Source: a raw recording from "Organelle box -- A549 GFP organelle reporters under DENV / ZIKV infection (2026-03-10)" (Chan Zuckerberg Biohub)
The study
Live human A549 lung adenocarcinoma cells, each well carrying one GFP-tagged organelle marker, were imaged in 3D on a spinning-disk confocal every 6 hours, either uninfected (two replicate wells) or infected with dengue or Zika virus.

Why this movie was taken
It is one of 32 uninfected control fields (wells A1 and B1) for the NPM1 marker, to set beside 8 dengue and 16 Zika fields. This field is from well B1; no virus was added. Left panel: GFP-tagged NPM1, a nucleolus marker, as a maximum projection that may not span the cells' whole depth, shown with gamma 0.7 and fixed contrast; the brightest parts can saturate. Right panel: label-free phase of the same field, one plane, reconstructed from brightfield. Scale 0.353 µm per pixel. Only 4 frames, at 0, 6, 12 and 18 h after the first, so cells can move, divide or detach unseen between frames. No correction for bleaching, drift or focus was added. The field was not chosen for what it shows and may be uneventful.

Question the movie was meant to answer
In uninfected cells, what do the NPM1 signal and the cells' number, shape and position look like over 18 h, and does anything change?

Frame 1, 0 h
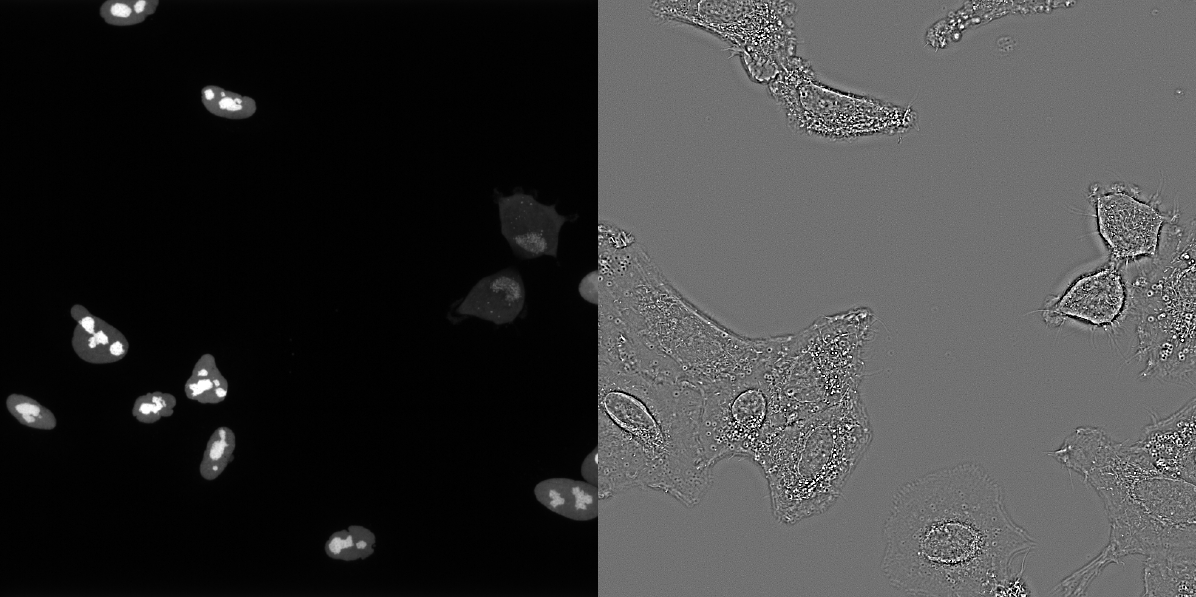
These are A549 lung adenocarcinoma cells, sparse and uninfected, each reporting its nucleoli through GFP-tagged NPM1. NPM1 is known to concentrate in the nucleolus's outer granular component, a liquid-like layer where ribosomal subunits are assembled, while exchanging with a dilute nucleoplasmic pool. Its distribution therefore tracks the state of the nucleolus, which stress, blocked rRNA transcription or mitosis can alter. This field sets the baseline against which dengue- and Zika-infected cells will be judged.

Most cells are in interphase with well-formed nucleoli: each nucleus holds one to several bright, irregular NPM1 bodies in a dimmer nucleoplasm, and the cytoplasm is nearly dark. Nucleolar number and shape differ between neighbours, and several nuclei are lobed or bulged, variation that is unsurprising in this aneuploid cancer line. Differences in brightness probably reflect how much tagged protein each cell makes.

Two compact cells on the right, joined by a narrow neck, are almost certainly sisters finishing division, although their separation was not filmed. NPM1 still fills their cytoplasm with a faint haze and a scattering of bright foci, and in each a small grainy patch, about 60 µm² against 120–260 µm² for the complete interphase nuclei, marks the re-forming nucleus. In other mammalian cells NPM1 is held in such cytoplasmic nucleolus-derived foci from late mitosis into G1, while prenucleolar bodies form inside the daughter nuclei (PMC3347620). The other cells are spread flat, alone or in small groups, and cover about 40% of the substrate, so there is open ground to move into.

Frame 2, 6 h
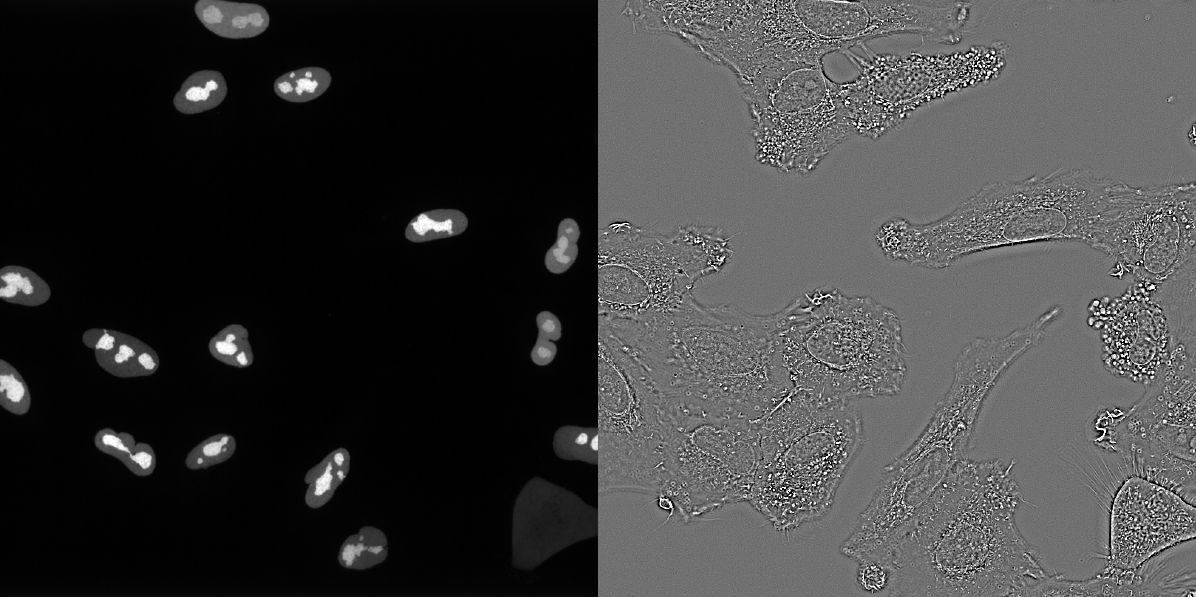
Most cells stay in interphase and keep their nucleoli while they migrate and spread, so that cells now cover about 60% of the substrate. In the lower-left group, the nucleus with the side bulge still carries three NPM1 bodies, and a neighbour looks to have gone from four to three. That could be fusion, which liquid-like nucleoli are known to do, or overlap in projection. Another nucleus is now strongly constricted, with a nucleolus stretched through its neck, suggesting that nuclear deformation reshapes the body inside.

The two compact cells are no longer recognisable. Near their old site lie two pinched nuclei whose cytoplasm is dark and whose NPM1 is shared unusually evenly: the nucleoli are only about twice as bright as the nucleoplasm, against about fourfold in most neighbours. They may be those cells after rebuilding, but a similar low-contrast nucleus already sat at the field edge beside them at 0 h, so matching is uncertain.

At lower right, one cell has contracted, with fine retraction fibres, and is probably in mitosis. NPM1 fills the whole cell with no nucleus or nucleoli outlined, as expected once the envelope has broken down and nucleoli have disassembled. A slightly darker band near its middle is where condensed chromosomes probably exclude the protein, although DNA is unlabelled. The angular outline fits a cell still held by its adhesions.

The field holds about three more cells, through arrival, division or both.

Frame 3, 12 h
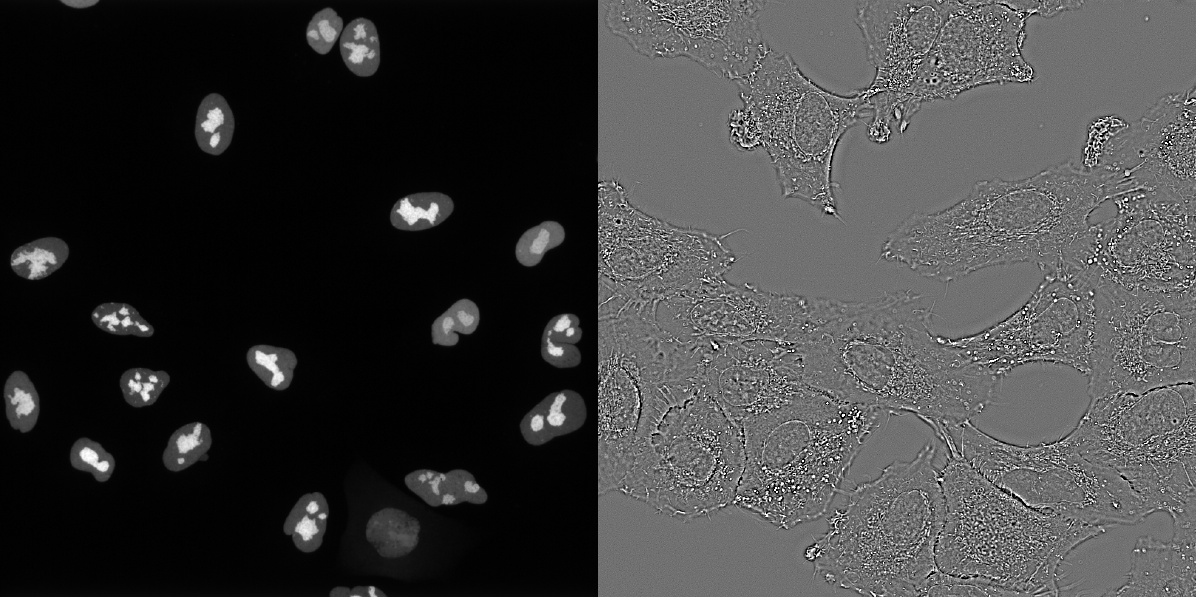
One cell in the lower-left group has probably divided. Its large bulged nucleus with three NPM1 bodies is gone, and two smaller nuclei of nearly equal size (about 165 µm² each, against 285 µm² before) lie in its place, each with several compact nucleoli plus tiny NPM1 specks and roughly half the old nucleus's NPM1 signal. Newly divided cells are known to rebuild nucleoli at several rDNA sites before these merge, so the pair fits early G1, though mitosis fell between frames.

A second cell, flat and near the lower edge, is probably just entering mitosis. It lies closest to the flat cell that had ordinary nucleoli at 6 h; now its nucleus is large and round (about 210 µm²), only patchy remnants of nucleoli remain, and faint NPM1 has reached the cytoplasm. In prophase NPM1 is known to leave the nucleolus and spread between the chromosomes (PMC3347620), and the cytoplasmic haze suggests the envelope is starting to leak. A newborn cell would be expected to have a smaller nucleus and a sister nearby. The cell contracted at 6 h has left its site and cannot be matched to any cell here.

Nearby interphase nuclei remodel: the constricted nucleus has rounded up and the nucleolus in its neck has shortened and thickened, while a neighbour's three bodies now appear as one elongated body, through fusion or overlap.

About four more nuclei are in view, some probably immigrants, and the cells form a more connected sheet.

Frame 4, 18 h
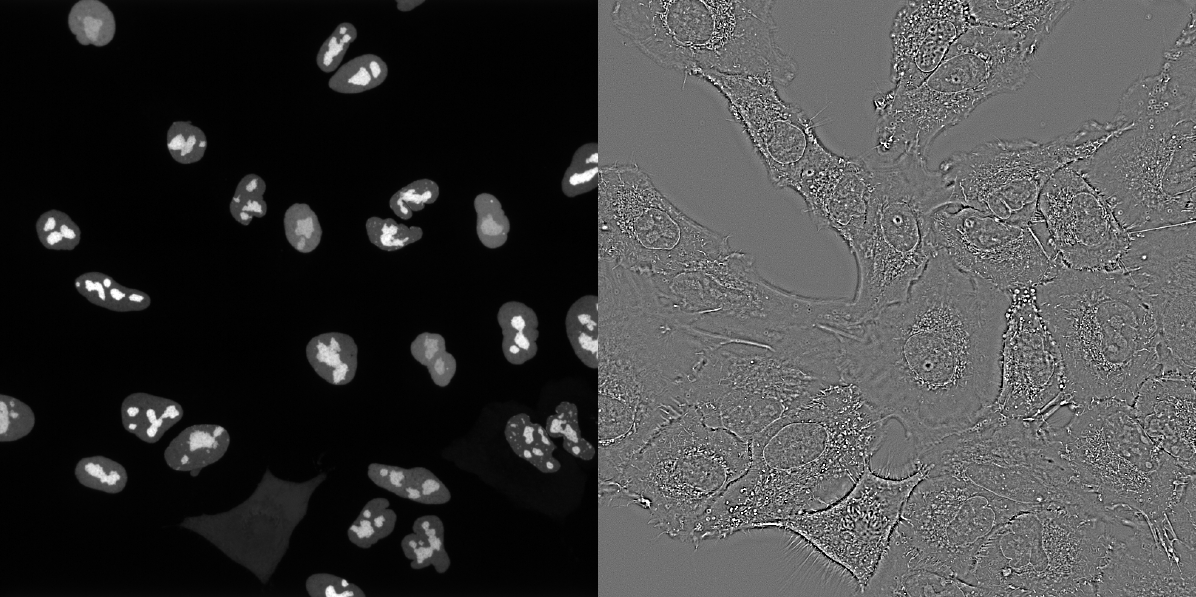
Several cells have divided or are dividing, helping the sheet fill in to about 80% of the substrate. At the right edge, two close nuclei hold compact nucleoli among many scattered NPM1 specks, and faint NPM1 lingers in the surrounding cytoplasm. This fits sister nuclei early in G1, still importing NPM1 and gathering prenucleolar material. Higher up, a similarly bright pair replaces one nucleus; its fewer specks and dark cytoplasm suggest later recovery. Where the flat cell was losing its nucleoli at 12 h, two nuclei of matching low NPM1 level now lie close together with well-formed nucleoli, probably its daughters after mitosis. Near the top, one nucleus has also given way to two smaller ones in adjoining cells, a likelier division than two arrivals.

An angular cell beside them, with retraction fibres, is in mitosis, probably prometaphase. NPM1 fills the cell, but a ring of short dark rods is cut out of it, and label-free phase shows matching rods arranged radially, as expected of condensed chromosomes. A neighbouring interphase nucleus seen at 12 h is gone, so this is probably that cell, not the one contracted at 6 h.

Elsewhere nucleoli persist. The pair born before 12 h has grown to about 210 and 250 µm² and lost most of its fine specks, as expected when nucleolar material gathers into larger bodies. A low-contrast nucleus is again pinched into two lobes, each with a nucleolus, although overlapping nuclei remain possible. About eight more nuclei are in view, about twice what these likely pairs explain, so immigration probably contributes.

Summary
NPM1 concentrates in the granular component of the nucleolus, where ribosomal subunits assemble, and exchanges with a dilute nucleoplasmic pool. In interphase cells it stayed that way throughout: bright irregular nucleoli, dimmer nucleoplasm, nearly dark cytoplasm. The cells migrated and spread, and visible nuclei or cells, including those cut by the edge, rose from about 13 at 0 h to 16, 20 and 28 at 6, 12 and 18 h, while the share of substrate covered rose from about 40% to 60, 73 and 83%, turning scattered groups into a connected sheet. Division contributed: two smaller nuclei replaced one large nucleus by 12 h, and about four further likely sister pairs appeared by 18 h, one with scattered NPM1 specks and faint cytoplasmic signal, as expected while nucleoli rebuild. Immigration probably added the rest. The few cells with diffuse or cytoplasmic NPM1 fit successive stages of the nucleolar cycle in different dividing cells: a pair finishing division at 0 h, a probable mitotic cell at 6 h, one losing its nucleoli in probable prophase at 12 h, and one at 18 h whose chromosomes stand out as a ring of dark rods.

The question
The movie answers mostly. All four frames show that uninfected cells normally keep NPM1 in distinct nucleoli, with variable number, shape and brightness, and no field-wide dispersal or loss over 18 h. Cell number about doubles, and cells shift position and form a sheet. Diffuse NPM1 occurs without infection in about one cell per frame, or two at 0 h, and here mitosis explains it; the same forms appear in other uninfected fields. That pattern alone should therefore not be scored as viral, and contracted or paired cells need checking for mitosis first. Six-hour gaps prevent reliable tracking, so individual divisions are inferred from snapshots, arrivals cannot be counted exactly, and nucleolar fusion cannot be separated from projection overlap. One field cannot give a normal mitotic rate.

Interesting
1. The flat cell near the lower edge can be followed by position and by its low NPM1 level: ordinary nucleoli at 0 and 6 h, dispersing ones at 12 h, and two matching nuclei with nucleoli rebuilt at 18 h. If so, nucleoli disassembled and re-formed within six hours. Confidence is moderate. Imaging every 10 minutes with a DNA dye would test it and time each step.

2. Two pinched nuclei near the right side at 6 h, probably seen again at 12 and 18 h with less or more of a waist, hold nucleoli only about twice as bright as their nucleoplasm, against about fourfold in most cells. They may be sisters, possibly descended from the compact pair, and the even sharing could reflect reporter level or weaker retention of NPM1 in the nucleolus. Confidence is moderate in the trait, low in lineage and cause. Lamin staining, 3D stacks, photobleaching recovery and continuous tracking would test it.

3. Likely newborn nuclei carry many small NPM1 bodies, whereas most others hold fewer, larger ones, and the pair born before 12 h lost its fine specks by 18 h while its nuclei grew. This suggests coalescence after mitosis, as reported in HeLa cells (PMC6879204). Confidence is moderate. Tracking nucleolar number and volume from anaphase in 3D, with and without RNA polymerase I inhibition, would test it.

